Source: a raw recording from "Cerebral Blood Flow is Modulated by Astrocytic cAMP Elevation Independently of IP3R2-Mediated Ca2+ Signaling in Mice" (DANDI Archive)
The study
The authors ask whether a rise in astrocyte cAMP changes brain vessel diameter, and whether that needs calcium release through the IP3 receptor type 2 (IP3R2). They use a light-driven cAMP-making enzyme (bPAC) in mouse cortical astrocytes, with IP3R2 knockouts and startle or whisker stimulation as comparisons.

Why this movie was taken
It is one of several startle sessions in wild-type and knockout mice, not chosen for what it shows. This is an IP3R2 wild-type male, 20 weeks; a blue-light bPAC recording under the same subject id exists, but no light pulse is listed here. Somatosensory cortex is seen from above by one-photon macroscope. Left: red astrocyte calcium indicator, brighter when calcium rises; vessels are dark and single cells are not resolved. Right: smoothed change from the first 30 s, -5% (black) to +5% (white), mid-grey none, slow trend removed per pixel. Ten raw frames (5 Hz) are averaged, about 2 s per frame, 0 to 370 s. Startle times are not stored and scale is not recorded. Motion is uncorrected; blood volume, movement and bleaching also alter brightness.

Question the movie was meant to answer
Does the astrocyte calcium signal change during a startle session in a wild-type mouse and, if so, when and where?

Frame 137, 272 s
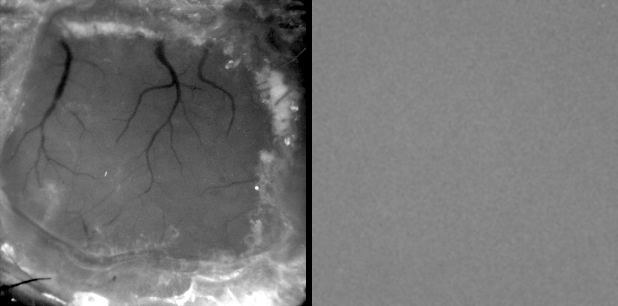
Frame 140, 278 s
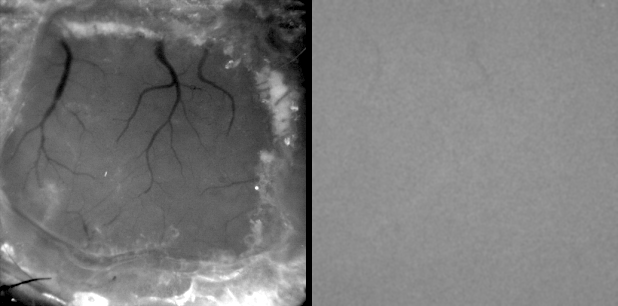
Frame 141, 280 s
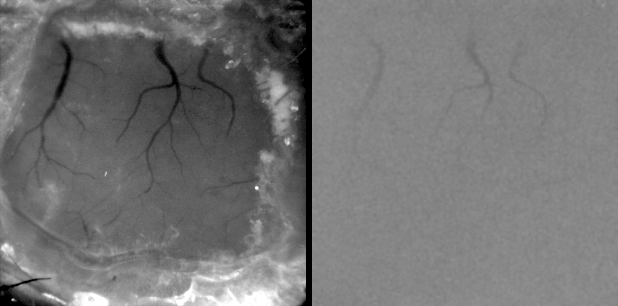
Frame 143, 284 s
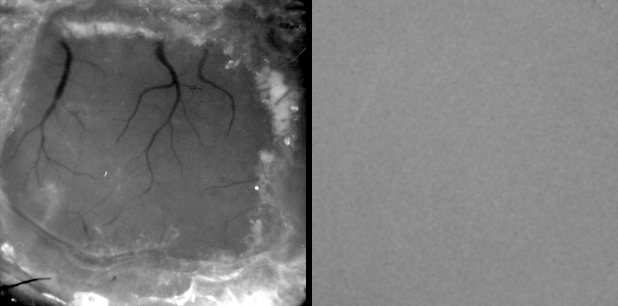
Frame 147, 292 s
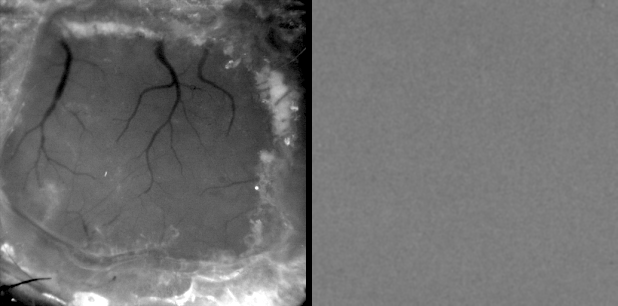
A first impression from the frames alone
Pial trunks fill with a brief dark pulse as the cortex brightens and then dips. At 278 s tissue is bright and two trunks are faintly dark. At 280 s all three trunks and fine central branches are dark while tissue falls back, and at 282 s the traces are gone. Weaker versions occur at 98-100, 158-160 and 220 s. A multiplicative light change would leave no vessel pattern, and no paired pale edge or field shift is evident. Clearing within 2 s is fast for active smooth muscle. Startle may push blood from small tissue vessels into veins, or raise venous pressure, so that tissue first loses and trunks gain absorber (inference).

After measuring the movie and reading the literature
Brain veins briefly darken once a minute
Once a minute, probably at each startle, large surface vessels that look like veins darken for two to four seconds while the tissue brightens and dips; this was clear in one normal mouse and two mice lacking the IP3R2 calcium channel, so part of the fast "calcium" signal is probably blood.

Tests that would settle the mechanism (5 Hz timing, a second wavelength, flow direction, axial or body movement) cannot be run on these averaged frames. What follows separates what is seen from what is inferred.

The reader saw three pial trunks darken for one 2 s frame at 280 s. That is real: vessel minus surround falls to -0.46% at frame 141, about four times the noise, in 3 of 3 trunks. Tissue brightens in the frame before, dips with the trunks, and recovers.

The reader missed the timing. The events lie on an exact 60 s grid, 6 of 6 trials negative, with no match in 5,000 random shifts. Startle times are not stored, so calling the grid startle is inference. On the same grid the dip is clear in 2 of 2 IP3R2 knockouts, again 6 of 6 trials each, and only weak, 4 of 6 trials, in the 2 other wild types. IP3R2-mediated astrocyte calcium is therefore not needed.

Is it optics? Lateral shift is 0.005 px or less and explains almost none of the pattern. In the main movie a sharpening pattern adds only 0.3% beyond the resting absorber pattern. Against me, a sharpness term does shift at the first bin here and at the second bin in one knockout, so axial movement keeps 15%. In that knockout a second vessel set brightens in 6 of 6 trials while the trunks darken, which one change of focus would not readily produce. This opposite sign is strong in 1 of 5 sessions only, small or marginal in two, and absent or unusable in two.

Why do the trunks darken? The reader proposed blood squeezed into veins or raised venous pressure. The profile deepens by 2.1% and widens by 0.35% here; in the knockout it deepens by 3.8% and does not widen. Simulated swelling widens the profile and more absorbing blood does not. This leans towards deoxygenated blood after a brief arterial constriction, 40%, with venous filling at 35%. That the trunks are veins and the bright set arteries is judged from branching and entry side alone.

The nearest paper opened, PMC11931294, shows draining veins responding within 2 s of locomotion, with the opposite sign. Blood-driven fluorescence rises at locomotion onset are known (PMC12119086). What is left as new is the minute-locked vein-like darkening without IP3R2. The source paper could not be opened, so it may already plot these sessions.

Practical message: in 3 of these 5 sessions, the first 4 s of the startle trace carry a clear vascular component, and should not be read as astrocyte calcium without correction.

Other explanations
1. Venous filling or pressure (reader's idea), about 35%. For: absorber is gained as tissue first brightens. Against: simulated 3% dilation gives 4-6% deepening with 0.8-2.6% widening; the knockout shows none. The main-movie ratio (0.35 to 2.1) does fit a poorly resolved small dilation, so it is not excluded.
2. Axial movement or focus, about 15%. For: with main vessels excluded, a sharpness term shifts at the event: main movie first bin -0.0135 (frame SD 0.009), KO rec_16130088 second bin -0.0125 (SD 0.0065), rec_16130073 first bin -0.008 (SD 0.008); over six trials the first two exceed noise, and in rec_16130088 sharpening adds 2% to the map fit. Against: in the main movie the term is absent at the darkest bin (-0.0017), sharpening adds only 0.3% beyond absorber, and bright and dark vessels coexist. Residual small vessels may confound the term.
3. Lateral motion, under 2%: 0.005 px or less at event bins in the four sessions measured, explaining under 0.6% of any map at the event bins.
4. Lamp or global light: under 3% for the vessel pattern; but the rim rises with the window (0.28 v 0.39%), so a global or scattered part of the tissue signal is not excluded.
5. IP3R2-dependent calcium as cause: under 3%, 2 of 2 knockouts show the dip.

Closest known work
Nearest: PMC11931294 (passages read): large draining veins of awake mice respond within about 2 s of locomotion onset. Same: early, vein-specific. Differs: locomotion, and opposite sign (haemoglobin falls, vein narrows).
PMC12119086 (passages read): in GFP mice apparent fluorescence rises at locomotion onset, attributed to vasoconstriction; vessel-like patterns appear. Same: blood mimics indicator signal. Differs: no startle or opposite vein/artery signs in passages read.
PMC10487464 (passages read): similar red macroscope preparation; light seen by awake mice gives arteriole responses ascribed to startle. No vein darkening in passages read.
PMC4922613 (passages read): arousal-linked global haemodynamics, not split by vessel there.
PMC6981284 (passages read): air-puff startle raises astrocyte calcium; vessels not addressed there.
Left as new: a minute-locked vein-like darkening, present without IP3R2, with a brightening vessel set seen clearly in one mouse.

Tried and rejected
Fixed 8% vessel mask failed in pale-vessel movies, replaced by a percentile mask. Trunk profiles empty through a mask bug, redone. First registration mixed drift with events, replaced by detrended fits.

Against my reading: the main movie's 'brightening' mask is mostly scattered pixels and high-pass overshoot beside trunks, so no arterial claim is made there; rec_16130073 fails the held-out test; rec_16130083 is not significant by fold minimum (p=0.35) and its best period is 43 frames; held-out darkening in rec_16130110 is only about 0.017% and its trunks first brighten (map correlation -0.15); a sharpness term shifts at some events.

Processing: detrending is slow and per pixel, and cannot make a 2 s vessel pattern; ten-frame averaging of lateral jitter would blur and pale vessels, not deepen them; averaging does hide onset order, and right-panel smoothing widens profiles, so widths came from the left panel (8-bit, gamma inverted). Not runnable: raw 5 Hz timing, a second wavelength, flow direction, body movement.

